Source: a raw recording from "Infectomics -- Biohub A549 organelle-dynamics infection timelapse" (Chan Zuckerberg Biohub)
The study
An archive of live human A549 lung adenocarcinoma cells carrying fluorescent reporters, imaged in 3D over time on Mantis, a correlative label-free and light-sheet microscope, with or without flavivirus infection. With this marker, 45 fields in five wells received Zika virus at MOI 5 and 9 fields in one well were uninfected controls.

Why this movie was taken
It is one of many fields collected to follow organelles during infection, and was not chosen for what it shows. Left panel: green, SEC61B (endoplasmic reticulum); magenta, pAL17 (viral infection reporter). From general knowledge, not the record, such flavivirus sensors are anchored in the ER and move into the nucleus once cut by the viral protease. Right panel: label-free phase of the same field, one plane. 57 frames, 30 min apart, 5 to 33 h after infection (taking the archive's 'hours post perturbation' as the first frame); 0.260 µm per pixel. Nine frames are empty and shown black. Fluorescence is a projection that may not span the cells' depth, shown at gamma 0.7 with fixed contrast; the brightest parts can saturate. Bleaching, drift and focus are uncorrected.

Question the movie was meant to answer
Do the distribution of the infection reporter, the ER marker and cell shape change over time after Zika virus is added, and if so when and in which cells?

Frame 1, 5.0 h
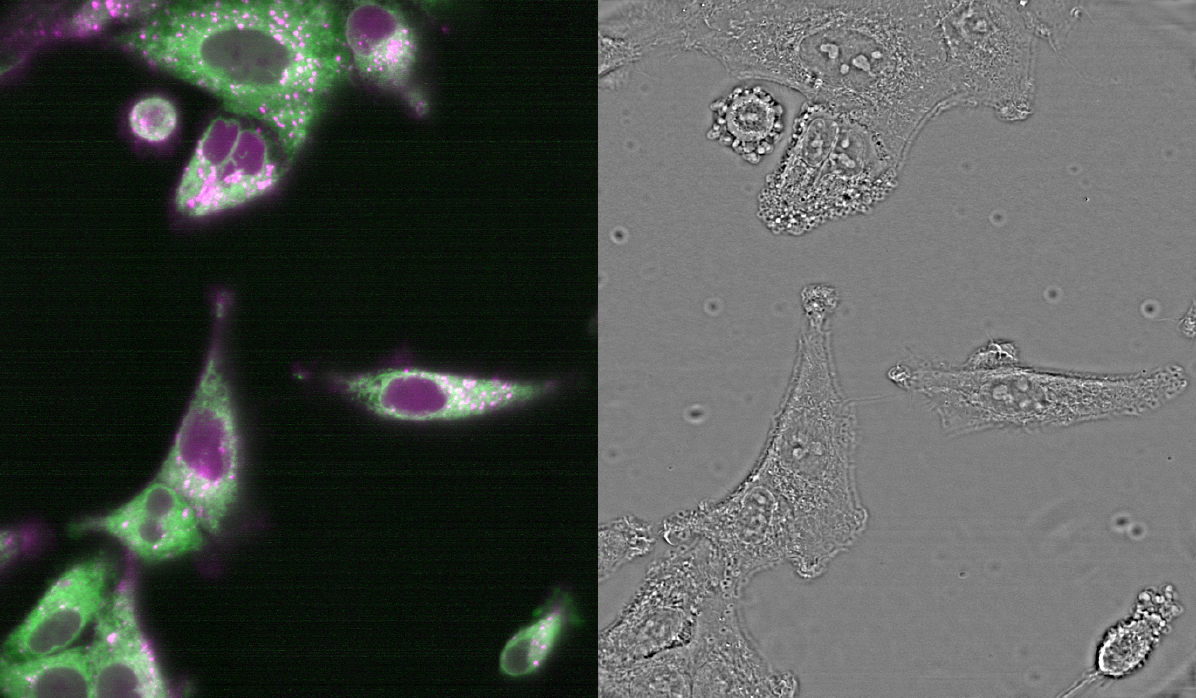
These A549 cells carry two ER-related readouts. SEC61B, a tail-anchored subunit of the protein translocon, marks the ER membrane, where secretory proteins are normally made. Zika virus also translates its polyprotein there and, in other work, remodels the membrane into replication compartments. The pAL17 sensor probably sits in the same membrane until the viral NS2B-NS3 protease cuts it, freeing a fragment to enter the nucleus. The experiment asks whether, and in which cells, that relocation precedes ER reorganisation and loss of cell shape.

At 5 h most cells are still attached and spread or spindle-shaped, with phase-visible nucleoli and a SEC61B-filled cytoplasm that outlines the nuclei. Cells differ in sensor level: it spans the cytoplasm and gathers in bright puncta, perhaps aggregates or lysosomes. Some nuclei, notably those of the elongated cells and the compact cell with two nuclear profiles, look sensor-rich mainly because they lack SEC61B: in the cells that can be followed they hold only about half to two-thirds of the sensor level of their own cytoplasm. Uninfected fields show the same balance, so this is most simply uncleaved background, and change within each cell will be the test. Two small cells are already rounded and blebbed, one beside the upper group and one near the lower edge; they may be stressed or dying, but this early their state cannot be assigned to infection.

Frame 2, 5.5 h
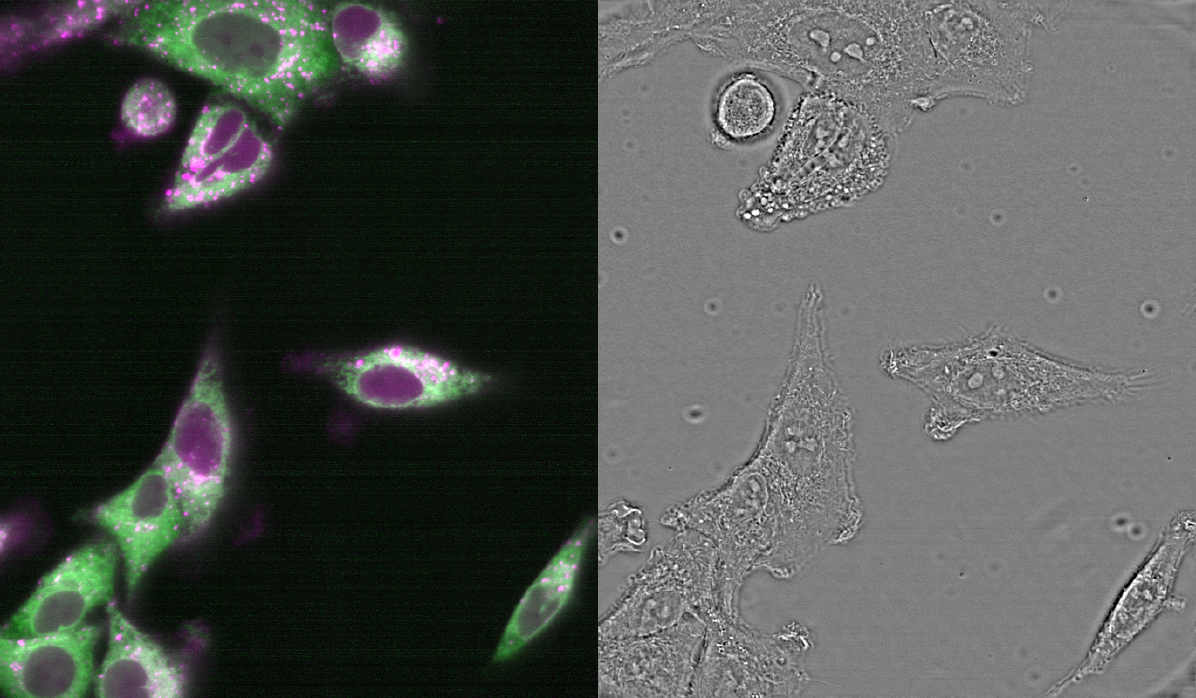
The cells are mainly remodelling their actin and adhesions, with no clear sensor relocation. The isolated spindle cell has shortened and broadened, pulling in its long end and pushing out a new ruffled protrusion on the opposite flank from its earlier one. The small blebbed cell near the lower edge has re-extended into a spindle. Such reversals within 30 min fit ordinary A549 motility, probably actomyosin contraction followed by renewed protrusion, and need no viral cause.

The round cell has lost its blebs and is now smooth-edged, still unspread and with distinct sensor puncta. This weakens my earlier reading that it was likely dying: its blebbing was reversible, though stress or a rounded division-related state remains possible.

The sensor-rich nuclei stay sensor-rich and the large upper cell's stays dim, so the cell-to-cell ranking holds, with no sign of new protease cleavage. In the compact cell, the nuclear lobes have changed shape while SEC61B still outlines them, suggesting a deformable, lobed nucleus or paired nuclei with an intact envelope.

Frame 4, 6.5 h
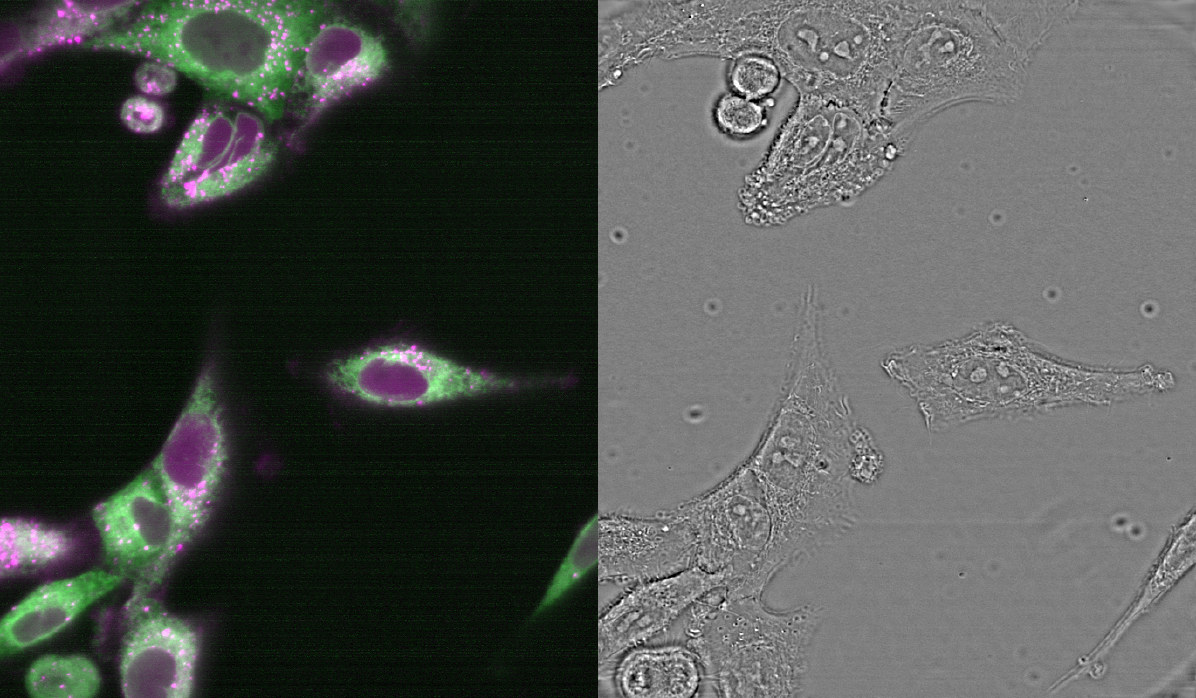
The small round cell has become two similarly sized round bodies, most simply by dividing: it was single and smooth at 6.0 h, and by 6.5 h both products carry SEC61B and sensor puncta. My stress reading therefore loses further ground, although no chromosome plate was seen and apoptotic fragmentation remains possible; respreading of both would settle it.

A second cell, in the lower cluster, detached its flat margins and rounded up by 6.0 h. By 6.5 h it is compact, with a bar-like structure in phase and no clear SEC61B-outlined nucleus, so it is probably in mitosis, when the envelope breaks down and its membrane merges into the ER. If so, rounding here reflects cell cycling rather than viral damage.

The isolated spindle cell has re-extended its long process, and a sensor-rich cell is migrating in from the side of the lower cluster. In the interphase cells that can be followed, nuclear sensor levels keep their ranking, giving no evidence of new protease cleavage.

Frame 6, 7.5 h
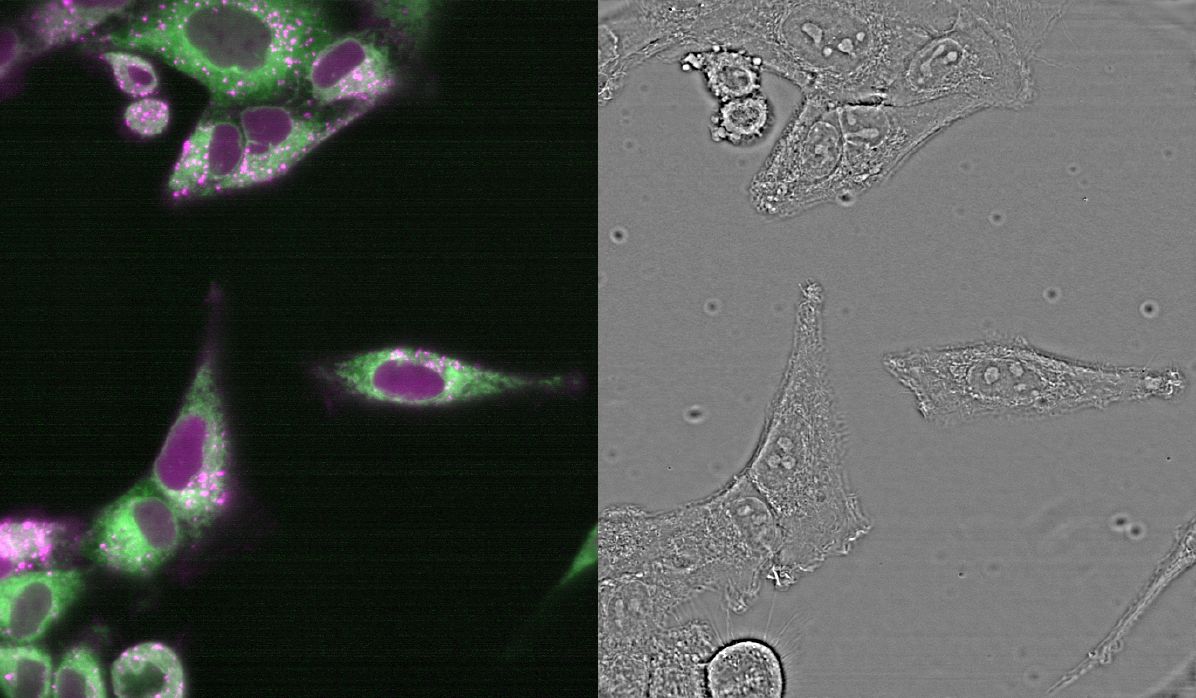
The cells are still cycling: one division finishes and another probably begins. The rounded cell in the lower cluster has given way by 7.0 h to two neighbours, each with a SEC61B-outlined nucleus, and both are flattened by 7.5 h. This supports the mitotic reading, with ER membrane rebuilding the envelopes. The sensor-bearing cell beside them was spread with a clear nucleus at 7.0 h. By 7.5 h it is round, trailing fine retraction fibres, and its nuclear outline is lost, so it has probably entered mitosis.

In the small pair, both bodies blebbed, then one began to spread around a re-formed nucleus, favouring daughters over apoptotic fragments; its sister is still round. Their sensor remains brightest in the cytoplasm, with the nucleus darker inside it, so division brought no relocation.

The compact cell has flattened, and its nuclear profiles are now separate bodies with a phase boundary between them. My single lobed nucleus idea is therefore unlikely: this is a binucleate cell or two close cells. The elongated cell's nucleus holds roughly a fifth more sensor than at 5 h, while the compact cell's nuclei fade. That rise is too small to call cleavage, but it is the first divergence between cells.

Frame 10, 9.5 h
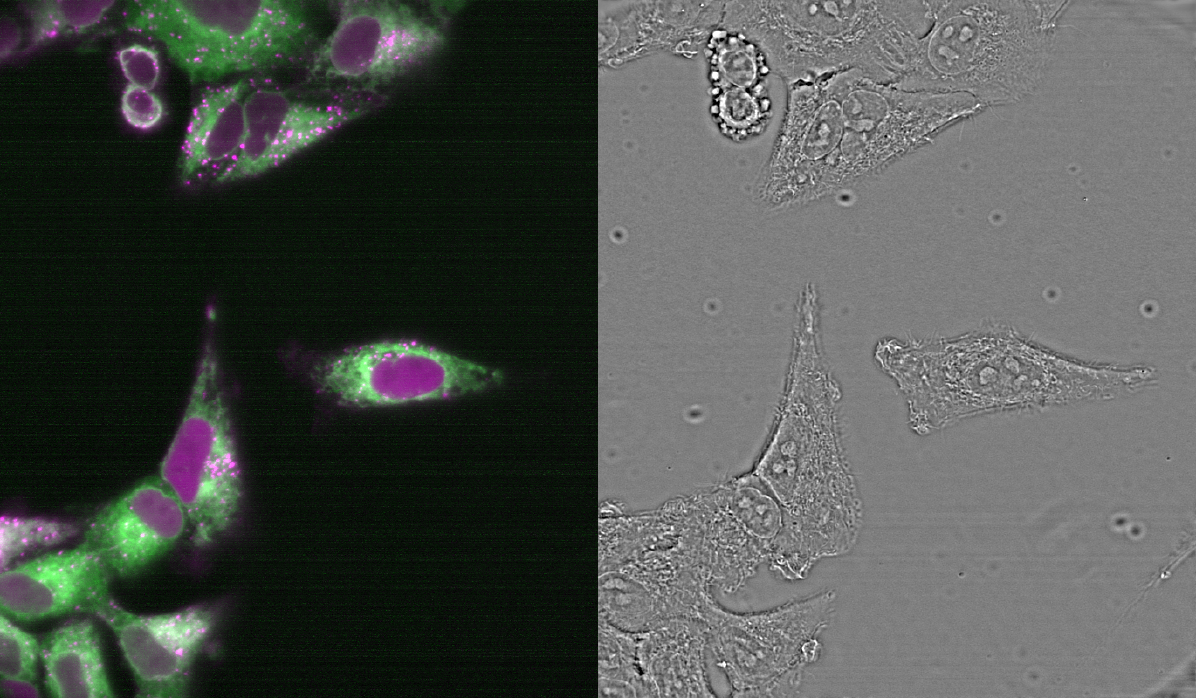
Sensor is beginning to accumulate in the nuclei of some cells, as expected if viral protease is now cutting it. Between 8.0 and 9.5 h nuclear signal rises in the spindle cell, the elongated cell and the neighbour touching it. In that neighbour the cytoplasm dims as the nucleus brightens, so its nucleus-to-cytoplasm ratio goes from about 0.7 to 1.2; focus or thickness would move both together. The spindle cell's nucleus also passes its cytoplasm. The compact cell's nuclei fall instead. In other work a similar ER-anchored reporter began entering nuclei about 8 h after dengue infection (PMC9640912).

The cells meanwhile reattach and migrate. The round cell in the lower cluster threw out a blebbing protrusion by 8.0 h. By 8.5 h it was flat again around a SEC61B-outlined nucleus, and it is a broad, ruffled cell by 9.5 h. That fits mitotic exit with envelope reassembly, but only one product is visible, so either a sister lies outside the field or the cell rounded without dividing.

In the small pair, both bodies now have nuclei, but sensor is brighter in the cytoplasm around them. Both remain round and blebbed after two more hours, and the one that had begun spreading has retracted. They are probably daughters failing to readhere, so stress is again plausible. The isolated spindle cell's ER has withdrawn from its long process while the opposite end broadens, probably a trailing end and a new front.

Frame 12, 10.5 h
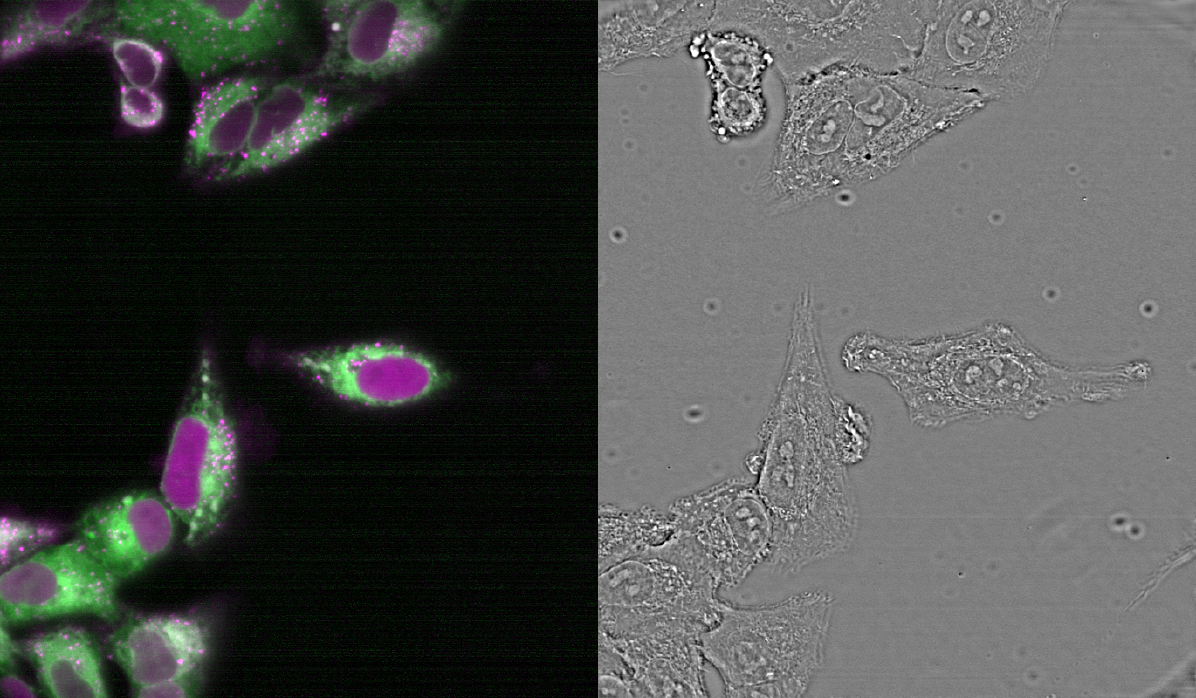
Two changes now run together in the same cells: sensor keeps moving into the nucleus and the ER regathers into compact clumps. In the elongated cell, SEC61B has withdrawn from the tip of the long process, leaving bright beads along it by 10.5 h, while phase shows the process itself still extended. A ruffle, absent at 9.5 h, has grown on the flank facing the spindle cell. Similar clumps appear in the neighbour touching it, beside the nucleus from 10.0 h. Retracting ER tubules could produce them; early viral remodelling is possible but unproven.

The elongated cell's nucleus has about 1.7 times its 5 h sensor signal and now slightly exceeds its cytoplasm; the spindle cell and the clump-bearing neighbour reach about 1.4 to 1.5 times theirs. The compact cell's nuclei keep falling, so the change is cell-specific and runs against any general loss of signal. Cleavage is the simplest reading.

The spindle cell's nucleus and ER have shifted toward its newer end, supporting that end as the front. The small pair remains round and blebbed, strengthening the failure-to-readhere reading. At the lower edge, a second nuclear profile has appeared beside the cell that reflattened; it may be the missing sister or a neighbour.

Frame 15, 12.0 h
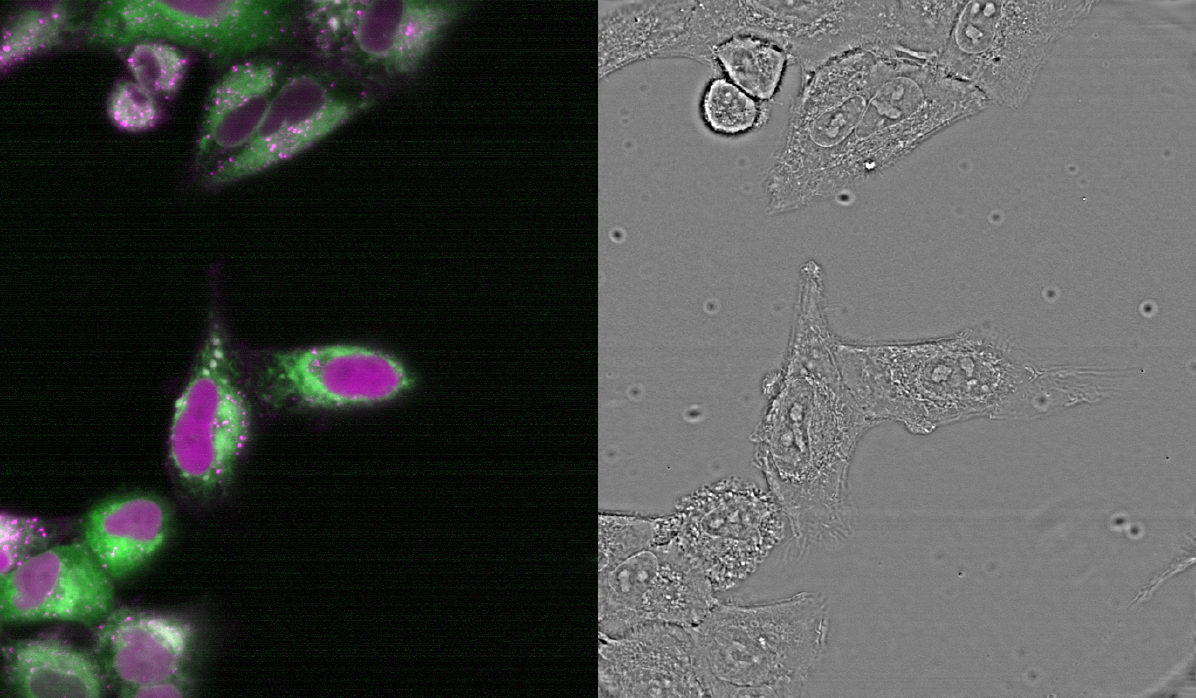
The spindle cell has migrated into contact with the elongated cell, which settles its polarity: its newer end was the front. The ruffle at that end touches the neighbour by 11.0 h and is gone by 11.5 h. The rear process thins into retraction fibres, and the nucleus and ER move forward. Loss of ruffling on contact suggests contact inhibition of locomotion.

The clump-bearing neighbour is contracting. Its surface becomes densely blebbed and its SEC61B compacts around an indented nucleus, still enveloped, so it is not in open mitosis. Stress, infection or early mitotic rounding could each explain this. Its nuclear sensor climbs while its cytoplasm dims, to a ratio near 2.5 by 12.0 h. Thickening would brighten both, so sensor is being transferred, as cleavage would do. The adjoining lower-cluster cell follows, its ratio reaching about 1.8, and the lower-edge cell's nucleus has begun to rise. The paired nuclei in the compact upper cell stay dim, at about half their cytoplasm or less.

The elongated cell keeps its ER beads, and its nucleus bends beside the dense ER. The small pair stops blebbing by 12.0 h but stays compact, so its stress looks reversible.

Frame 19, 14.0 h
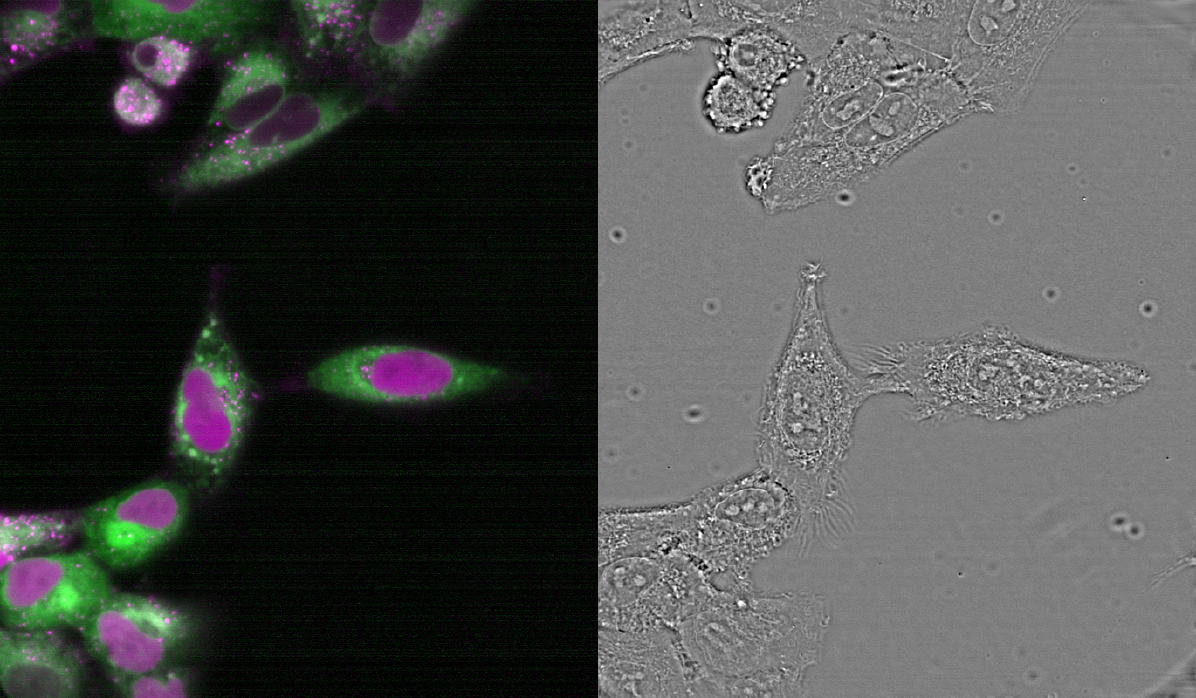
Nuclear sensor accumulation now spans most of the followed cells of the lower group, and dense ER masses form alongside it. By 14.0 h the nucleus-to-cytoplasm ratio is about 2 to 3 in the spindle cell, the elongated cell, the clump-bearing neighbour and the two cells beside it, against roughly half in the compact upper pair. The order of onset differed by hours between cells, which fits protease activity starting asynchronously.

The clump-bearing neighbour stays blebbed through 13.5 h, then smooths and lengthens by 14.0 h without dividing, so mitotic rounding is unlikely. Its ER does not relax with its shape: a dense juxtanuclear mass forms by 13.0 h and indents the nucleus, and the adjoining cell gains a similar, smaller focus. Zika gathers SEC61B-marked ER into dense perinuclear regions rich in viral RNA in other cells (PMC7708840), so this is a candidate viral effect, but overexpressed SEC61B or stress could also do it. The elongated cell's beads now flank both ends of its nucleus.

The spindle cell is reversing after contact, consistent with contact inhibition of locomotion. Its front narrows by 14.0 h to a tether and retraction fibres, still touching the elongated cell, while its nucleus and ER move back into the former rear. The small pair blebs again, so its pause was only temporary.

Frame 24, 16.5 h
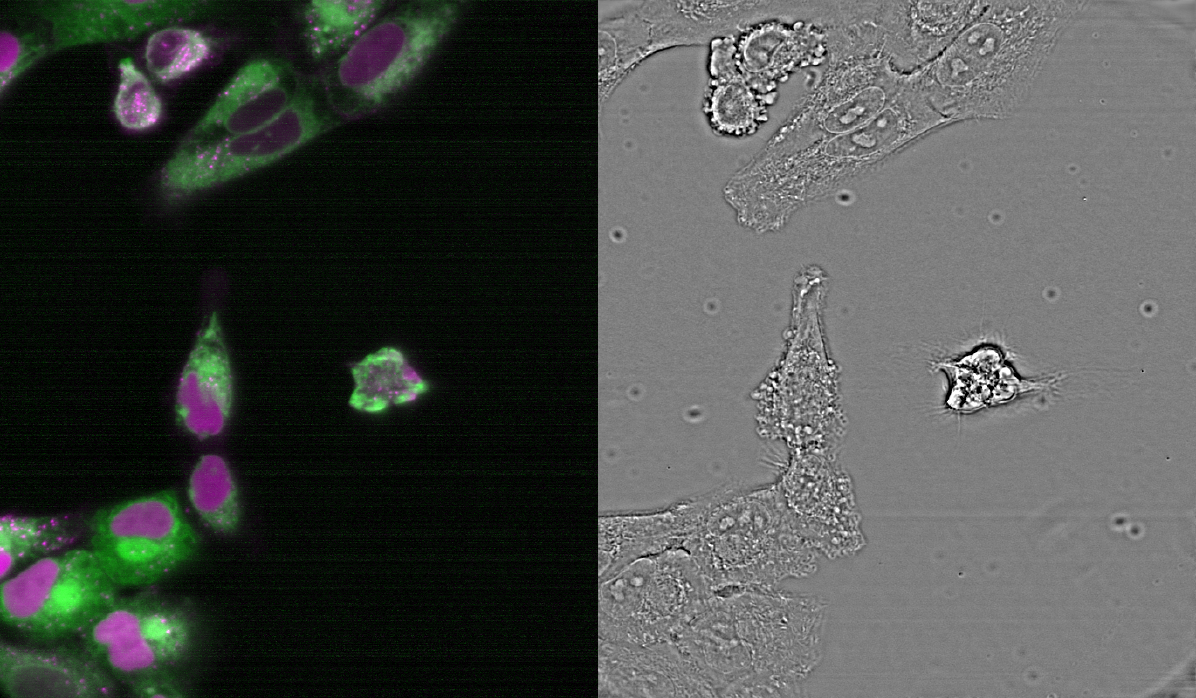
Two sensor-rich cells meet opposite fates: the spindle cell probably dies and the elongated cell divides. The spindle cell narrows at 14.5 h, its ER dense around an eccentric nuclear signal. By 15.0 h it is a blebbed ball with SEC61B in peripheral clumps and most nuclear sensor lost. It stays shrunken through 16.5 h, suggesting apoptosis; infection could be the cause, but one death cannot show it.

In the elongated cell, sensor leaves the nucleus and fills the cytoplasm by 15.0 h, as expected when the envelope opens. The cell contracts into a lens, then becomes two daughters by 16.0 h, whose nuclei refill strongly by 16.5 h. This supports post-mitotic re-import of an existing soluble pool, without new cleavage. Its ER beads are gone, so they were reversible and are weaker evidence of viral remodelling.

The lower cluster's juxtanuclear ER masses persist, and one neighbour's nucleus becomes lobed beside its focus, so remodelling there remains a candidate viral effect.

